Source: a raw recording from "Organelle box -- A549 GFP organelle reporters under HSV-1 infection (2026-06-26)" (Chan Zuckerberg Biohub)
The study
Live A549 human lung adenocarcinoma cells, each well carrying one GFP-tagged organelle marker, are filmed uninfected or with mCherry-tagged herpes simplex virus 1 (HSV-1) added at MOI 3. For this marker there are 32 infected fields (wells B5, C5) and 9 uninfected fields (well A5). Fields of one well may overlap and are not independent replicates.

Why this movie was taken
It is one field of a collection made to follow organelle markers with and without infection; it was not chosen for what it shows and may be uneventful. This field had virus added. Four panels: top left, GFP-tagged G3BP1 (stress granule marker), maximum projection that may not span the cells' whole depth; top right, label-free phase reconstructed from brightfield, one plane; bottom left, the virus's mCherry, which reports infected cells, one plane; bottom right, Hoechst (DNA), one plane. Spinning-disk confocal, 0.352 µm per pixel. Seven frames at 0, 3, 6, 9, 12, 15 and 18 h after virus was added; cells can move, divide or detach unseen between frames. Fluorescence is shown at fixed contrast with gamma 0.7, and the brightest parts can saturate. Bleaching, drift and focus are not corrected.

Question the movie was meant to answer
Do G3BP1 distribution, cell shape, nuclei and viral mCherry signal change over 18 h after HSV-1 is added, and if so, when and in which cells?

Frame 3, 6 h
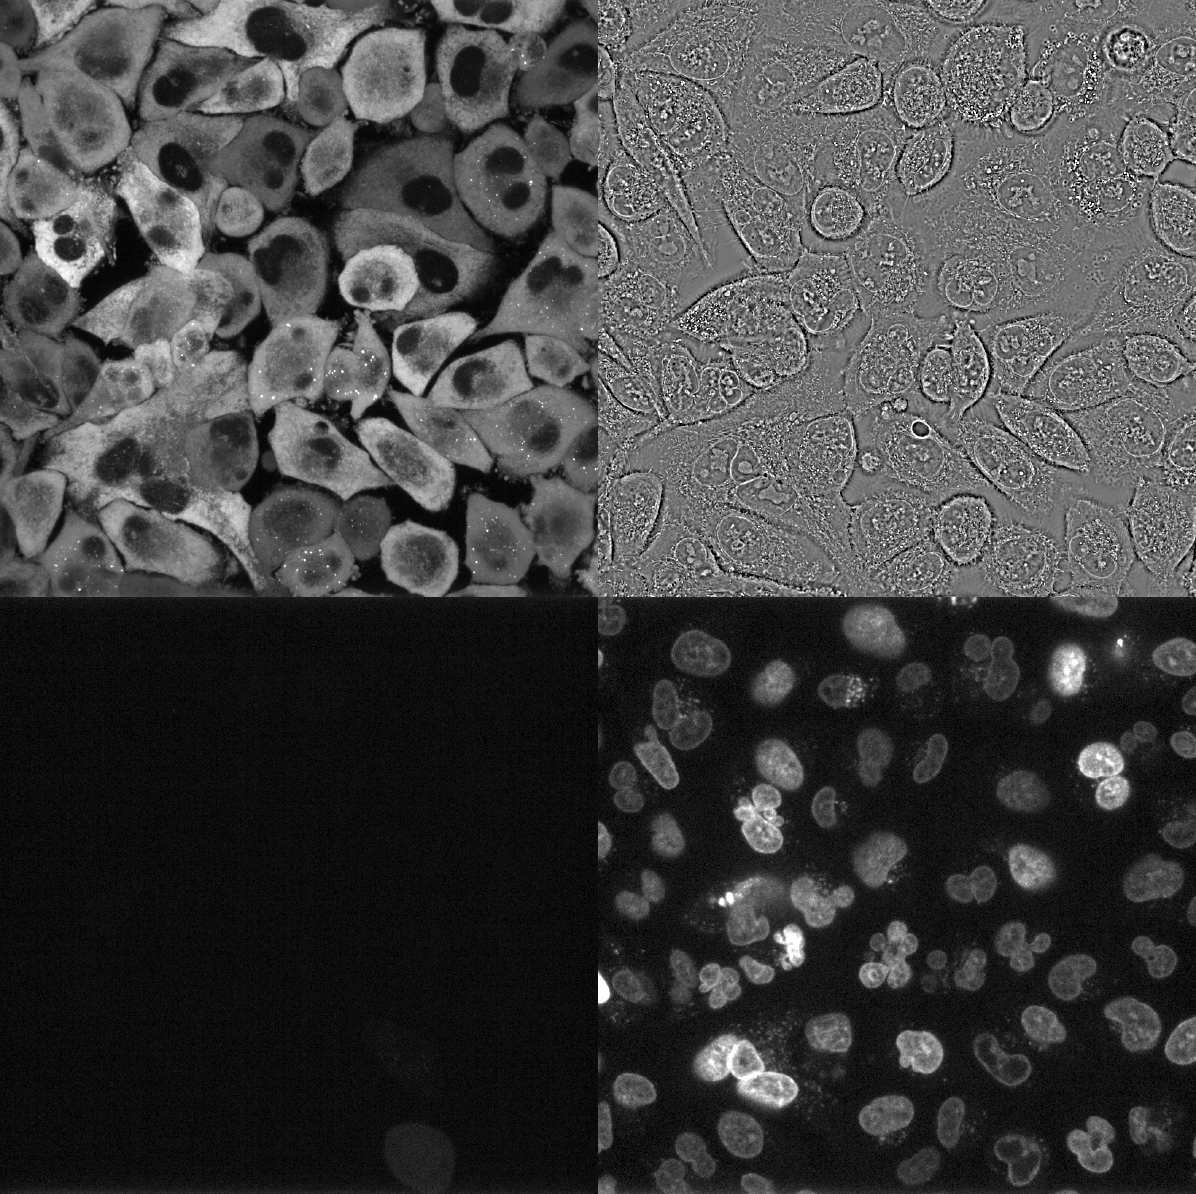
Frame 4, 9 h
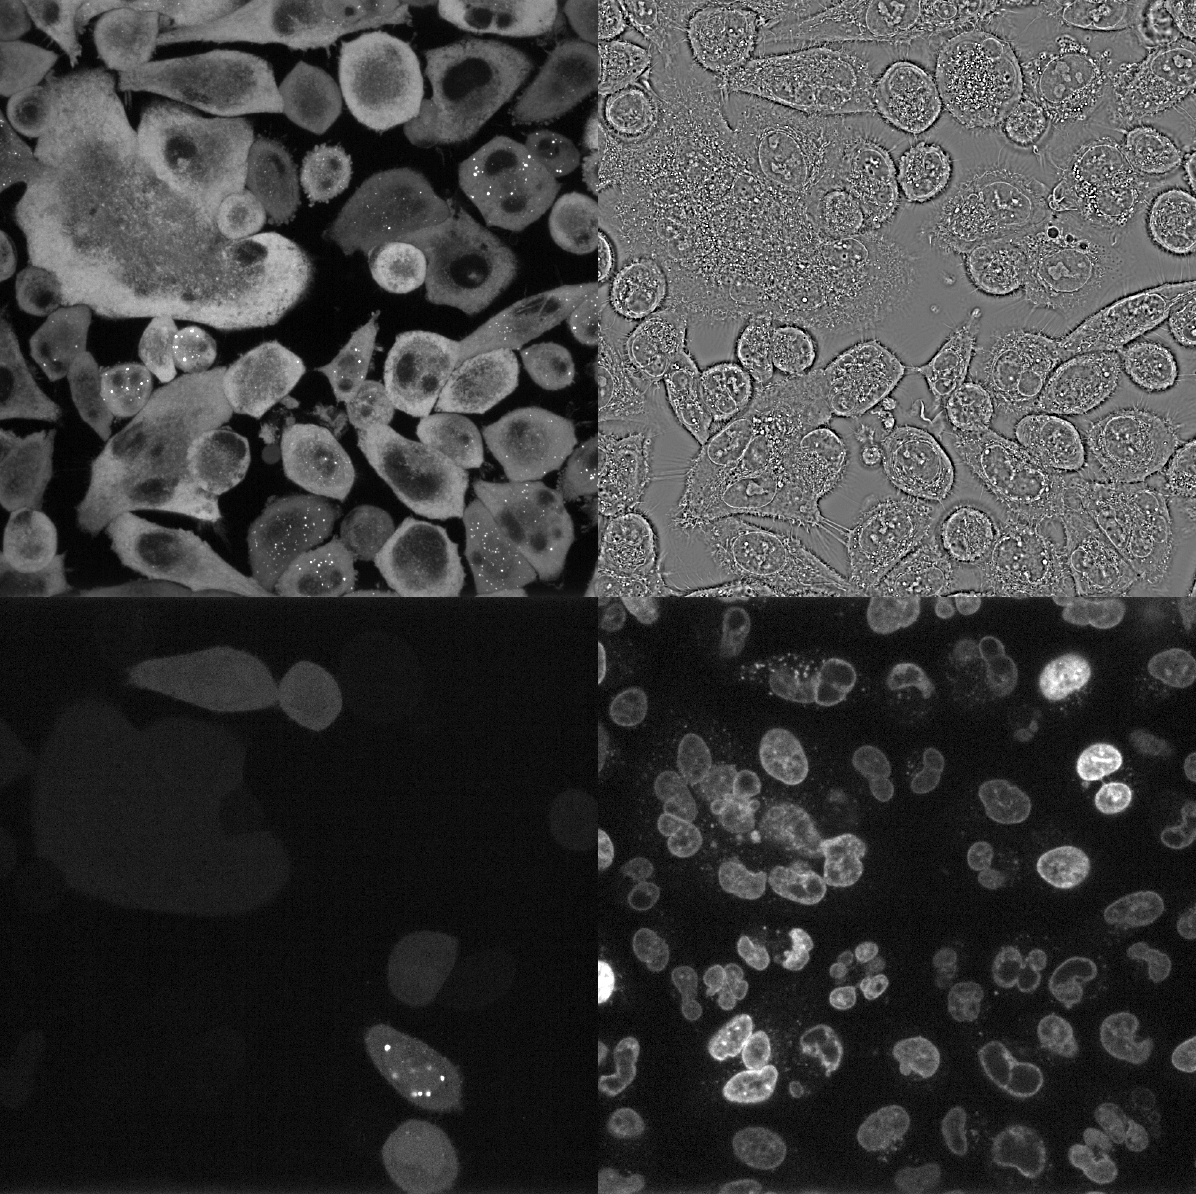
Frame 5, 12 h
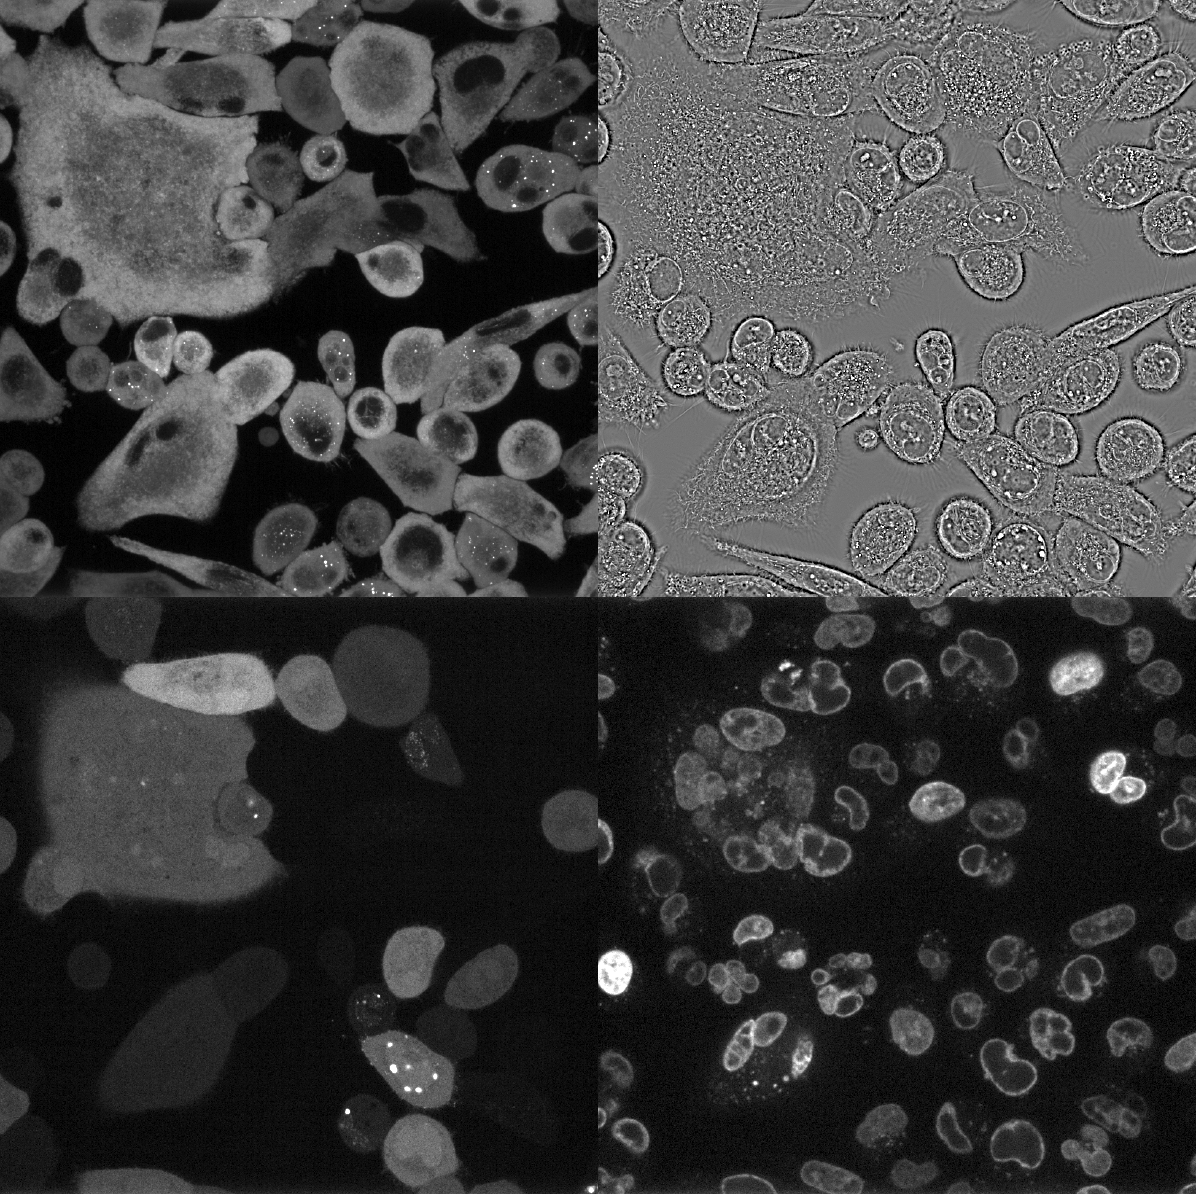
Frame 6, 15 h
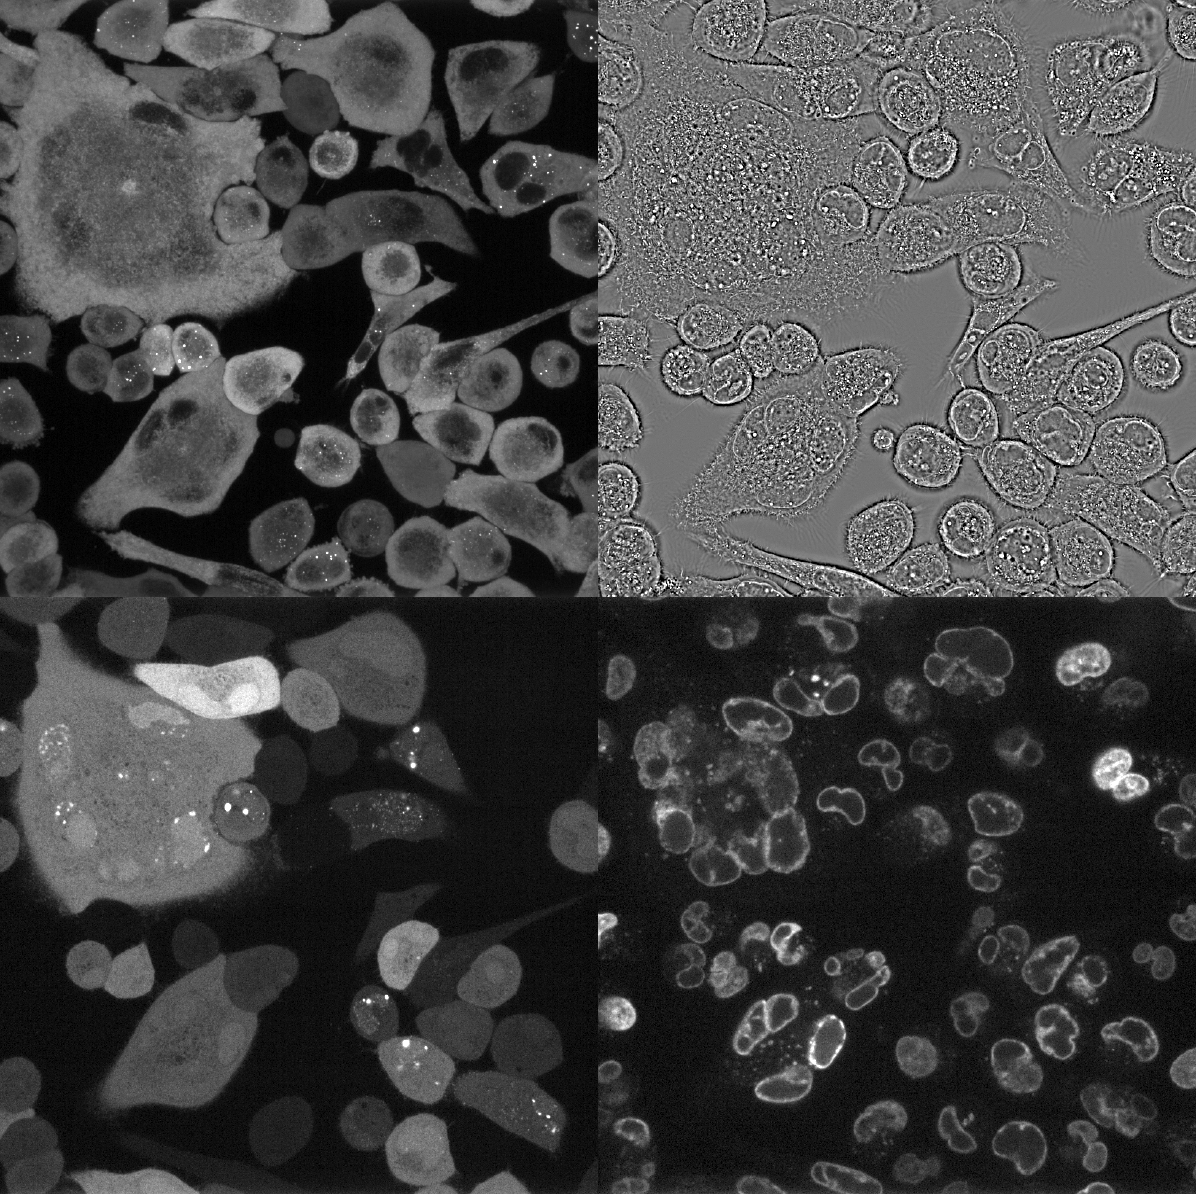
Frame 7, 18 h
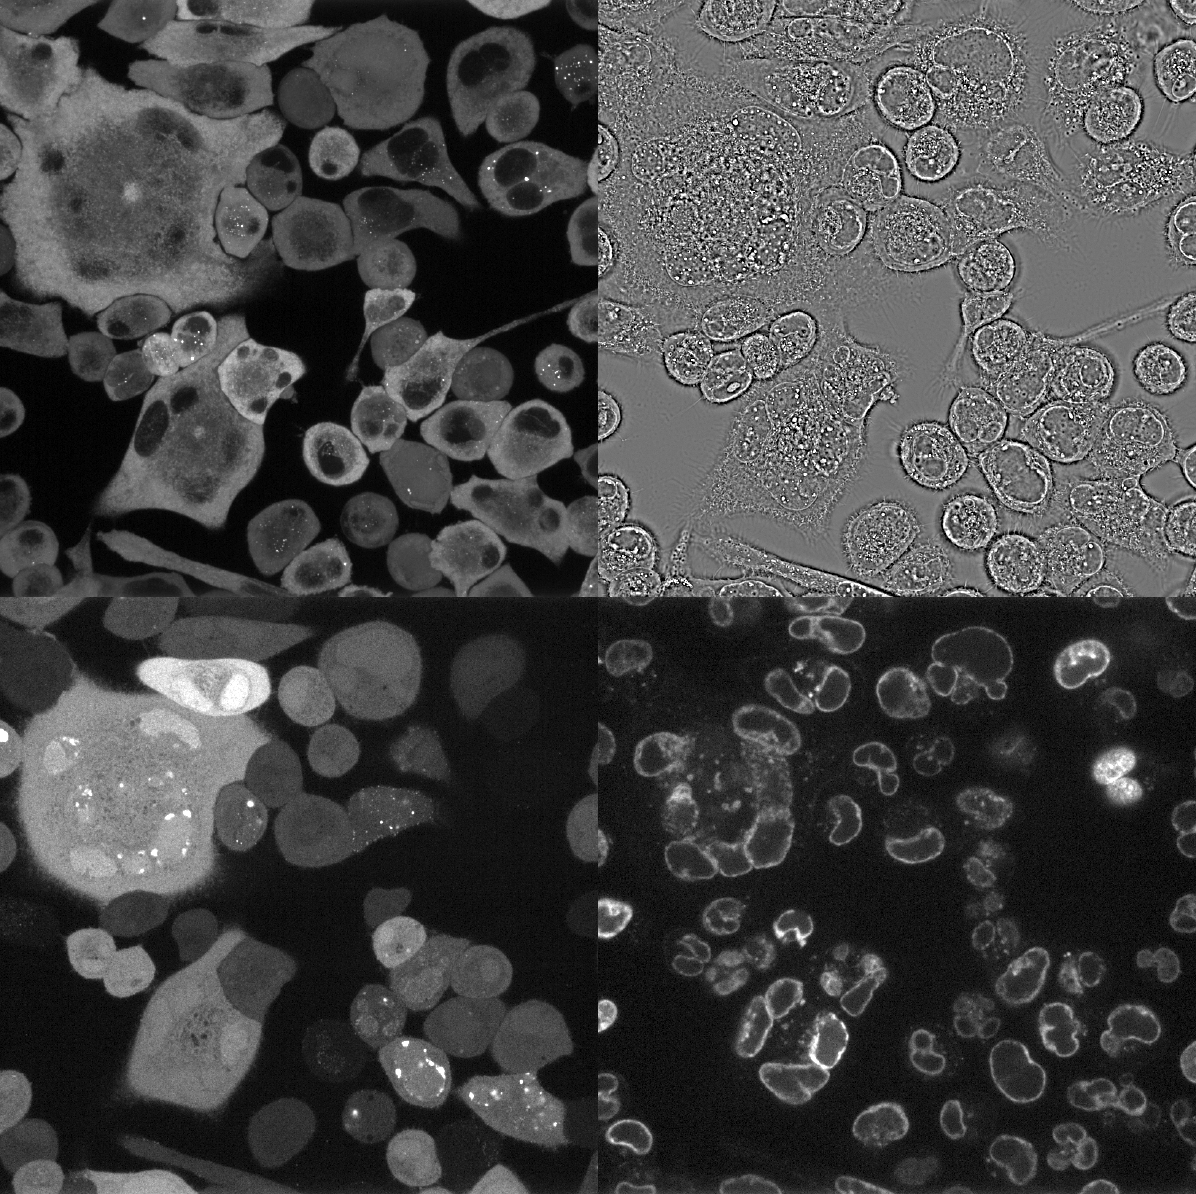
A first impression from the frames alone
Nuclei sharing one cytoplasm are in different viral states. By 15 h some syncytial nuclei are evenly filled with mCherry, some are studded or flanked by puncta and others are not enriched, and the difference persists at 18 h. Diffuse viral proteins should be available to all these nuclei. The mismatch therefore suggests that accumulation depends on whether each nucleus holds a replicating genome, or how many, and not on the shared cytoplasm. Natural fusion could offer a test of nucleus-autonomous infection. The single optical plane may hide mCherry in some nuclei, so the differences could be partly depth effects.

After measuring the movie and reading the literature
Nuclei in one fused cell differ in virus
In a giant cell made when herpes-infected cells fused, nuclei sharing one cytoplasm held unequal red viral signal at 15 h, but by 18 h most of that difference had gone, and why they differed cannot be told from this movie.

The test that the idea needs, counting viral genomes in each nucleus, cannot be run on these images, and a z-stack of mCherry does not exist here. A second need, lasting difference, came out against the claim in the named cell.

Infected cells fuse into a giant cell by 9 h, and viral mCherry fills its cytoplasm. At 15 h the nuclei are unequal. Six of eight measured nuclei have strong Hoechst rims; three of these (D, G, A) stand at 1.32-1.42 times the cytoplasm and two (E, F) at 1.16-1.17, when empty cytoplasm patches vary from 0.93 to 1.07. By 18 h the five strongly rimmed nuclei lie between 1.22 and 1.33. None of the measured nuclei is truly unenriched: even H, with a weak rim, is at 1.10 and 1.12. The one densely studded nucleus has no rim and is probably grazed by the plane.

Three other multinucleate cells were measured. A lower-left cell seemed to keep one brighter nucleus with a common reference, but this vanished after allowing for cell thickness. In C_5_3 two nuclei stay brighter than the other two for 3 h, with puncta turning smooth. In B_5_5 a pair stands at 1.77 and 1.13, the dimmer with a weaker rim. So inequality occurs in two of three other infected movies, in one cell each; the uninfected movie shows no mCherry.

Single-plane imaging could produce part of this: the depth at which a nucleus is cut, cell thickness and marginal chromatin all change the ratio, and the record does not say that Hoechst and mCherry share a plane. GFP projection played no part in the measurements. Saturation touches spots, not diffuse medians.

What causes the differences is untested. The idea that dim nuclei lack replicating genomes is not supported, because dim E and F show the cleared centre and bright rim seen in infected wells; an automatic rim measure exceeds 1.5 in 0 of 207 uninfected nucleus-frames. This usually accompanies productive infection (established knowledge), but is not a genome count, and rim contrast was also my in-plane criterion. Differences in genome number remain possible.

I favour staggered progression blurred by sectioning, an inference. The nearest paper opened, PMC5671993, shows HSV-1 mCherry onset differing by more than 3 h between separate cells; only the comparison inside a fused cell is left as new. C_5_3 and B_5_5 stand against simple catch-up. A z-stack with genome labelling would decide.

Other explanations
1. Nucleus-autonomous genome presence or number, as proposed: about 20%. The needed test, genome number per nucleus, cannot be run here. For: C_5_3 and B_5_5. Against the 'no replicating genome' form: at 18 h all 7 of 7 measured nuclei of the main syncytium have Hoechst rims (fitted-outline contrast 1.63-3.21) as do 7 of 8 at 15 h (1.88-3.37), weakly enriched E and F included. By an automatic rim measure, 0 of 207 uninfected nucleus-frames exceed 1.5, versus 46-70% of nuclei in the four infected movies at 15-18 h; the two rim measures differ, so this supports but does not calibrate the point. Rim contrast was also my in-plane criterion, so it cannot show that a nucleus without a rim lacks infection. Genome number as such is not excluded.
2. Depth, thickness and chromatin exclusion as the whole cause: about 15%. For: H, B and D at 18 h have weaker rims; changing the reference changed R and much of the ranking; rim-enrichment rho 0.52 and 0.54 but p 0.18 and 0.22. Against: E and F at 15 h have strong rims yet lower signal; automatic all-nuclei data show no consistent link.
3. Leakage, or import and export differences of an unnamed mCherry product: about 5%, not testable.
4. Saturation, bleaching, frame error: under 3%; nuclei are compared within a frame.

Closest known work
Nearest: PMC5671993 (opened). Same: HSV-1 mCherry reporter, onset differing by more than 3 h, authors favouring events within the nucleus as the main source of variation. Differs: separate Vero cells, NLS reporter, no shared cytoplasm. What is left as new is only the comparison between nuclei inside a fused cell.
PMC4038623 (opened): VZV cultures with syncytia, nuclei with punctate IE62 and little TK read as early infection. Differs: VZV, fixed, and the passages read do not say differing nuclei share one cytoplasm.
PMC5161387 (opened; abstract): expression correlates with genomes initiating infection, per cell.
PMC6546242 (opened): few, unequal replication compartments within one cell.
PMC7948757 (opened): reporter stages co-occur between cells.
PMC13556964 (opened) and PMC3033373 (opened): syncytium review and VZV polykaryons; no nucleus-by-nucleus comparison in passages read.

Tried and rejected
A local-ring reference was biased by cell edges and packed nuclei, and some 18 h ellipses were misplaced; refitted in a check. The first placebo had an upper tail of 1.42-1.46 in the main syncytium, so it was no null; excluding Hoechst and spots brought the 99th percentile to 1.07. R as a stable outlier did not survive the thickness surface. That surface is itself an extrapolation under nuclei, and no usable placebo was obtained for three of the seven cell-frames (n = 0, 0 and 9). The all-nuclei rim-enrichment test was inconsistent. Ten searches found no nucleus-by-nucleus HSV-1 syncytium study; that is not proof of absence.

